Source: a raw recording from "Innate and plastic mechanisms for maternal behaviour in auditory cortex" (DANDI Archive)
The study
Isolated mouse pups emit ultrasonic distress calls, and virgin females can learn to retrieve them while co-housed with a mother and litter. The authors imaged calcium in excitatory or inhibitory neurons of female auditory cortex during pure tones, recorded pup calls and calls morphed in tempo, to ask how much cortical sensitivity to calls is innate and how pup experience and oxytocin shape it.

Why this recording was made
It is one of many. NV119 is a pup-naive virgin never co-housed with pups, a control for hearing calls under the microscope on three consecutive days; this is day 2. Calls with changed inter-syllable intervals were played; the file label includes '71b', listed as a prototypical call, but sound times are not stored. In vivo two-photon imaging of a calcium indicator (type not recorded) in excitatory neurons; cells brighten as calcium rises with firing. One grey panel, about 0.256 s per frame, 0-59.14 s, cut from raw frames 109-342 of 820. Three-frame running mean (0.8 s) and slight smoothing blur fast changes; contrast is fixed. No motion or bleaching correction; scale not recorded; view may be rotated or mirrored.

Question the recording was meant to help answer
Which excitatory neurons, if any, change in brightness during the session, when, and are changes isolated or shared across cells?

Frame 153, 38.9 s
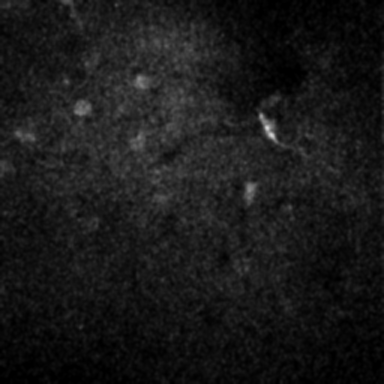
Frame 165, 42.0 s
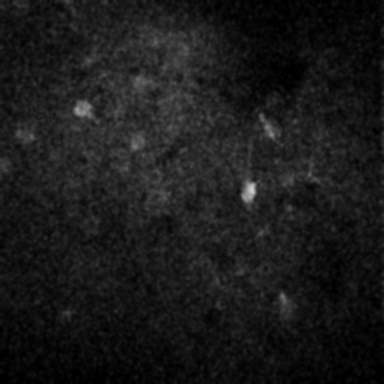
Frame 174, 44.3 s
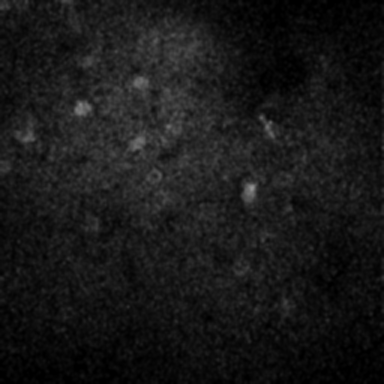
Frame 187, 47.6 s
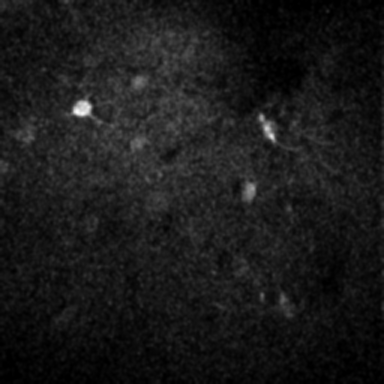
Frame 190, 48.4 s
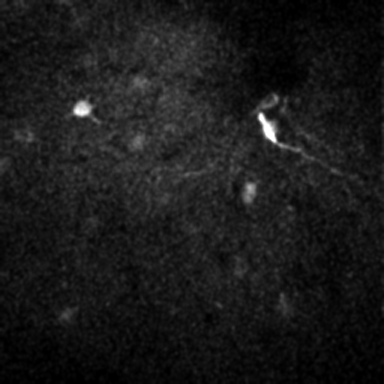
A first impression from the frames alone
The brightest soma fires at nearly even intervals of about 5 s in the last third of the clip. The notes put its peaks near 37.1, 42.5, 47.9, 52.7 and 58.6 s, so the gaps are about 5.4, 5.4, 4.8 and 5.9 s. The peaks differ in size, but their spacing is much more even than earlier in the clip, where rises at 7.4, 11.8, 14.8, 22, 28.4 and 30 s are irregular. The notes rejected a drive repeating every 4 s and never tested this later rhythm. Repeated sound presentation, a slow brain-state rhythm or intrinsic bursting could all produce it. Five events are few, the smallest are weak, and some coincide with depth shifts.

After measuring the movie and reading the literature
Brain cell's five-second rhythm not proven
One bright neuron in a mouse's hearing cortex flares five times about five seconds apart near the end of the clip, but a smaller real flare breaks the pattern and ordinary irregular activity would produce such a run a few times in a hundred or more.

Two decisive tests could not be run: alignment to sound onsets, which are not stored, and the full 820-frame recording. Everything below concerns one cell and 24 s.

Seen. The brightest neuron brightens at all five listed times, 37.1, 42.5, 47.9, 52.7 and 58.6 s. All parts of the soma rise, frame shifts are 0.3 pixel or less, and two inactive neighbours do not follow. The small rises at 42.5 and 58.6 s survive motion correction. The 0.8 s running mean could merge close events but not create 5 s gaps (inference); the excerpt ends at the fifth event, so whether the run continued is unknown.

A sixth event, at 45.3 s, is also real and about two thirds the size of the 42.5 s event. With it the spacing has a coefficient of variation of 0.35, like the 0.37 of all 14 events in the clip. Without it the value is 0.08. Leaving it out is not arbitrary: every amplitude cut from 220 to 420 units does so, whereas lower and higher cuts break the pattern. Two early runs, near 4-22 s, are moderately even too (0.17-0.18).

Chance. With a free amplitude cut an equally even run arises in 3-8% of irregular sequences; with one skipped event, 4-11%; choosing among late events, 4-18%. With no such freedom it is rare, 0 of 5000 own-interval shuffles. The late autocorrelation peak has P = 0.07, and almost vanishes over the clip. The test finds 87% of injected rhythms. Since the cell and window were picked after looking, this is weak evidence for a rhythm, not none.

Other cells and movies. Of 15 late events in 7 other cells, 7 lie near this cell's onsets where about a third would by chance; 1 of 7 cells is individually unusual, uncorrected. The pooled test gives P = 0.14 and there is no 5.3 s locking. None of 5 other movies clearly repeats it; 2 of 78 cells in six movies have an equally even run.

Inferred. Irregular activity of a very active pyramidal cell is most likely, about 67%; regular call playback, about 24%, is the main open rival; mechanism is untested. Irregular firing in this cell class is known (PMC6737089), as is a sparse population with a few very active cells (PMC2214813). The source paper could not be opened, so its trial interval is unknown here.

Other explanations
1. Calls at a fixed trial interval driving the larger rises, about 24%, untested for lack of sound times. For: calls were played; 7 of 15 late events in 7 other cells lie within 0.8 s of an onset of this cell (about 32% expected by chance); cell H alone exceeds shifted combs at P = 0.037, uncorrected over 7 cells, and D reaches P = 0.08. Against: the other 5 cells do not (P = 0.17-0.88), the pooled population does not (P = 0.14), and late events of the others show no 5.3 s locking (vector strength 0.13, n = 15). Sparse, tempo-selective responses could hide a drive.
2. Slow brain-state rhythm, about 5%. B and E correlate negatively with this cell in the last third (-0.24, -0.31), C at 0.29, D at 0.57 (mostly one episode near 48-52 s); whole-frame mean at 0.65, which includes the cells' own light and was not corrected for it, so it counts weakly for this rival.
3. Intrinsic rhythmic bursting of this cell, about 3%. Against: event at 45.3 s, variable size, no repeat at the matching position.
4. Motion, focus or processing artefact, about 1%. Against: measurements in checks. The 0.8 s running mean can merge close events but is too short to make 5 s gaps (inference).

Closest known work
Nearest: PMC6737089 (opened, passages). Two-photon imaging of pyramidal cells in awake mouse auditory cortex; firing is highly irregular (CV 1-2) and correlations heavy-tailed, with and without tones. Same: area, cell class, method, irregular activity. Differs: inferred spikes, tones 4-6 s apart, not pup calls. What would be new here is only a brief regular run at about 5 s in one cell, which is not established.
PMC2214813 (opened, passages): awake rat auditory cortex, sparse lognormal firing with few very active cells. Differs: rat, cell-attached recording.
PMC8387235 (opened, passages): pup-call playback, photometry and single units; the passages read give no trial interval.
PMC5603709, PMC3527822 (not opened, search abstracts): spontaneous activity and cortical state.

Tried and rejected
A check used wrong cell positions and was discarded. Deconvolution in a check was over-penalised; only its autocorrelation is used. A check crashed, rerun as a check. The onset-slope detector kept only 47.4 and 52.2 s of the late events in this cell, being too strict for an always-active trace, so its interval and coincidence values for this cell are not relied on. My first draft called the five-event subset a selection without testing an amplitude cut; a check shows the subset follows from a wide range of cuts, so that wording was withdrawn and the verdict softened. Depth or motion as the cause was tested and rejected.

